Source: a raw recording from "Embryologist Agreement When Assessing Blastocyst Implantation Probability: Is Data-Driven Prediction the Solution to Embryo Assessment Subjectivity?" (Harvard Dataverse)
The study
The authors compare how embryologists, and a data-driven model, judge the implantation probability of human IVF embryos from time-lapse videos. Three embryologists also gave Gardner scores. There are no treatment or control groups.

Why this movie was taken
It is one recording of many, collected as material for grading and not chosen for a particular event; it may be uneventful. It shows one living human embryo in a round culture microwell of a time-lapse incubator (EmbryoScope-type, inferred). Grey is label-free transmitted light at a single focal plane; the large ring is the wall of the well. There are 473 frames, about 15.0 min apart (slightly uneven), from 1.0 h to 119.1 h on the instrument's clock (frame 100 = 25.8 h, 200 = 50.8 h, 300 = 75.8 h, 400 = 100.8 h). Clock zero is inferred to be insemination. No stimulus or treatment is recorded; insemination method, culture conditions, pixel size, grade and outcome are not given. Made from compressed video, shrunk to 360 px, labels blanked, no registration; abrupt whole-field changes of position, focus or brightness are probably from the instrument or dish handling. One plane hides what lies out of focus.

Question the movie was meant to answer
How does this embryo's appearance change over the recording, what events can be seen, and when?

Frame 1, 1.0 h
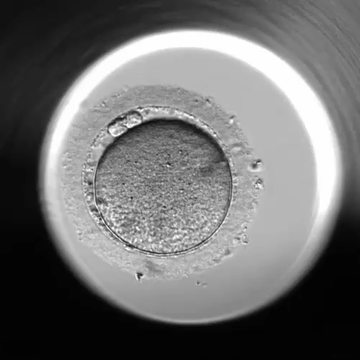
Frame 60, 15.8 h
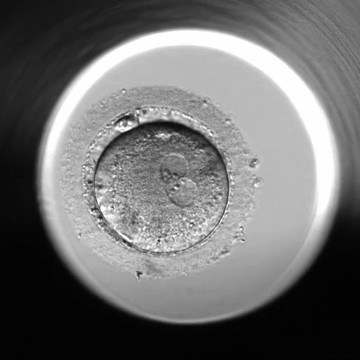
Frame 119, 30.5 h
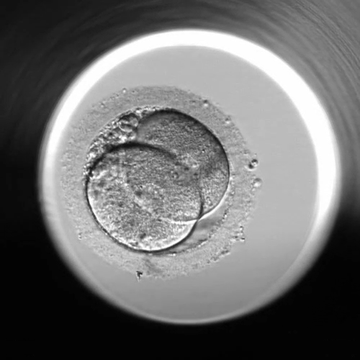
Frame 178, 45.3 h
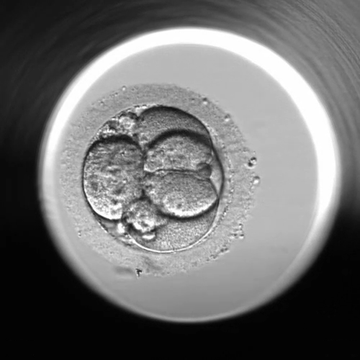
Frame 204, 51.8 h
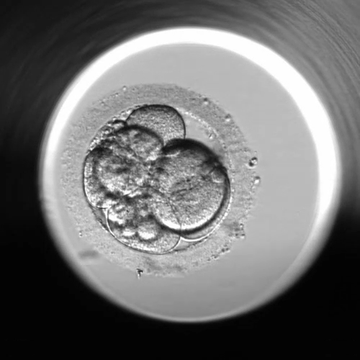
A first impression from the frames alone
The zona breach lies on nearly the same bearing as a dark streak and edge notch already present at 1.0 h. Seen: at 1.0 h a dark streak runs inward from a notch in the egg's edge, roughly 90-100 degrees from the polar body by eye. A dark patch stays in about that place in the zygote and at 31-34.5 h, although the cytoplasm beneath it has been repartitioned, which suggests part of it belongs to the zona or lies out of focus. Material emerges at 113.6 h on nearly the same bearing. Particles stuck to the outer zona keep their places, so the coat has not turned noticeably. Known: ICSI needles usually enter about 90 degrees from the polar body. Inference: the streak may mark the injection path and the breach may reopen it, giving the puncture idea in note 18 positional support.

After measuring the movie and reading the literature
Embryo leaks where an early coat mark faded
In one human embryo, a small slit-like mark in the egg's coat, seen at one hour and gone within about five hours, lies within about two degrees of where cells push out four and a half days later; a reopened sperm-injection hole is the likeliest but untested cause.

First, the limits. Neither insemination records nor other focal planes are available, so the needle origin is untested. The only other embryo opened that breached showed no early slit, and in the main embryo the mark cannot be told from controls after about frame 20.

A human blastocyst must break its coat, the zona, to hatch. Here the first bleb is outside the coat in frame 451, about 113.6 h, and absent one frame earlier. The first reader proposed that the breach lies on the bearing of a dark streak and notch seen at 1 h, perhaps a needle track.

That match is only approximate. Three specks on the outer coat map the breach to 26.8 +/- 1.9 degrees in the first frame, with 1 degree of rotation; the result is stable when any speck is dropped. The notch is 8 degrees away and the streak's inner end 11. The patch also stays in place through the first division, so it is not simply a path through cytoplasm.

A closer match was missed. A radial slit-like mark inside the coat lies 0.6 +/- 1.8 degrees from the later breach. It is visible in single frames, halves by about frame 5 and is under a tenth of its strength by frame 20. No other bearing in this coat shows a comparable fading mark, though a less selective survey separated it only modestly. It was picked after the breach side was known. A slow focus or tilt change could mimic some fading, since the coat shifts up to 2 pixels; averaging and projection did not create the mark.

Mark and breach are about 97 degrees from the polar body, near the usual injection angle. In CGBE_1021 the bleb also lies roughly 92-97 degrees from its polar body, but it is out of focus. RLOF_915 and XPPH_1178 do not breach. Thus the slit match is 1 of 2 breached embryos, and the quarter-turn geometry 2 of 2, too few for a rule.

A reopened ICSI puncture is the best explanation, at about 0.65. Coincidence, handling damage and a sperm-made gap remain; the last is proposed in mice. Herniation through small slits of ICSI blastocysts is known from Inoue 2019, as cited in PMC8933899. What may be new is mapping a mark at 1 h to the breach in the same embryo; Inoue and the source paper were unread. Blind marking of early slits across the 143 movies, with insemination records, would decide.

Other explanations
1) Coincidence: mark is a fold or debris and the breach is independent, about 0.2. A +/-4 deg window is about 2% of the circumference (inference), but choosing the mark afterwards weakens that number. 2) Streak/notch itself is the injection track (reader's version), about 0.05: it misses by 8-11 deg and the patch survives cleavage. The frame-1 notch could still be a membrane dent from the same needle entering obliquely; not separable here. 3) Non-ICSI coat damage from denudation, or a sperm-made gap, about 0.08; mouse work proposes hatching from sperm gaps. 4) Laser assisted hatching, about 0.02: no large clean hole in the frames inspected. 5) Pure imaging artefact, small: the slit is in single raw frames 1-6, not only in averages, and zona texture beside it stays sharp. A slow small tilt or focus drift taking a permanent mark out of focus is NOT excluded, because the coat shifts about 1.5-2 px between frames 1 and 30.

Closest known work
Nearest opened: PMC8933899, human EmbryoScope study. It says the ICSI pipette makes a small zona hole and cites Inoue et al. 2019 (not opened; not found) for a small slit in some ICSI blastocysts with trophectoderm herniation. Same: small slit, herniation, ICSI cause. Left as new: within one embryo, a mark seen at 1 h mapped to the breach at 113.6 h; the passages read do not do this, but Inoue may. PMC5383253 (opened): mouse; small ICSI or assisted-hatching holes linked to figure-eight hatching; no tracing of a needle mark. PMC5911372 (opened): mouse; hatching proposed from sperm-made gaps; with drilled 5 um holes a small cell mass emerged but the embryo then hatched elsewhere; different species and cause. PMC12401136 (abstract only): polar body at 6 or 12 o'clock, injection at 3 o'clock, bovine. PMC7015891 (abstract only): mouse hatching sites relative to inner cell mass; no needle.

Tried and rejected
Automatic particle tracking drifted and automatic outer-coat circle fits were wrong on their overlays; hand-picked specks with error propagation replaced both. The first contrast score did not isolate the slit well; projection and controls replaced it. Streak as cytoplasmic needle path rejected. Slit in CGBE_1021: none near bearing 20-36 deg (amplitude at most 0.17, correlation at most 0.42). Matched filter in the others: RLOF_915 0 hits with amplitude and correlation >0.5; XPPH_1178 1 marginal hit (the listed 176 deg peak, 0.56/0.53) in a debris-rich, irregular coat that does not breach, so the filter has some false positives. Following the spot after frame 20 gave values within control scatter whether or not aligned; weak positive values of 0.1-0.26 in frames 220-340 from another alignment did not hold and are not used. My earlier 1-2 deg by-eye rotation for CGBE_1021 is widened: a two-speck vector turned 5.5 deg by frame 430, so the polar-body angle is about 92-97 deg (inference).

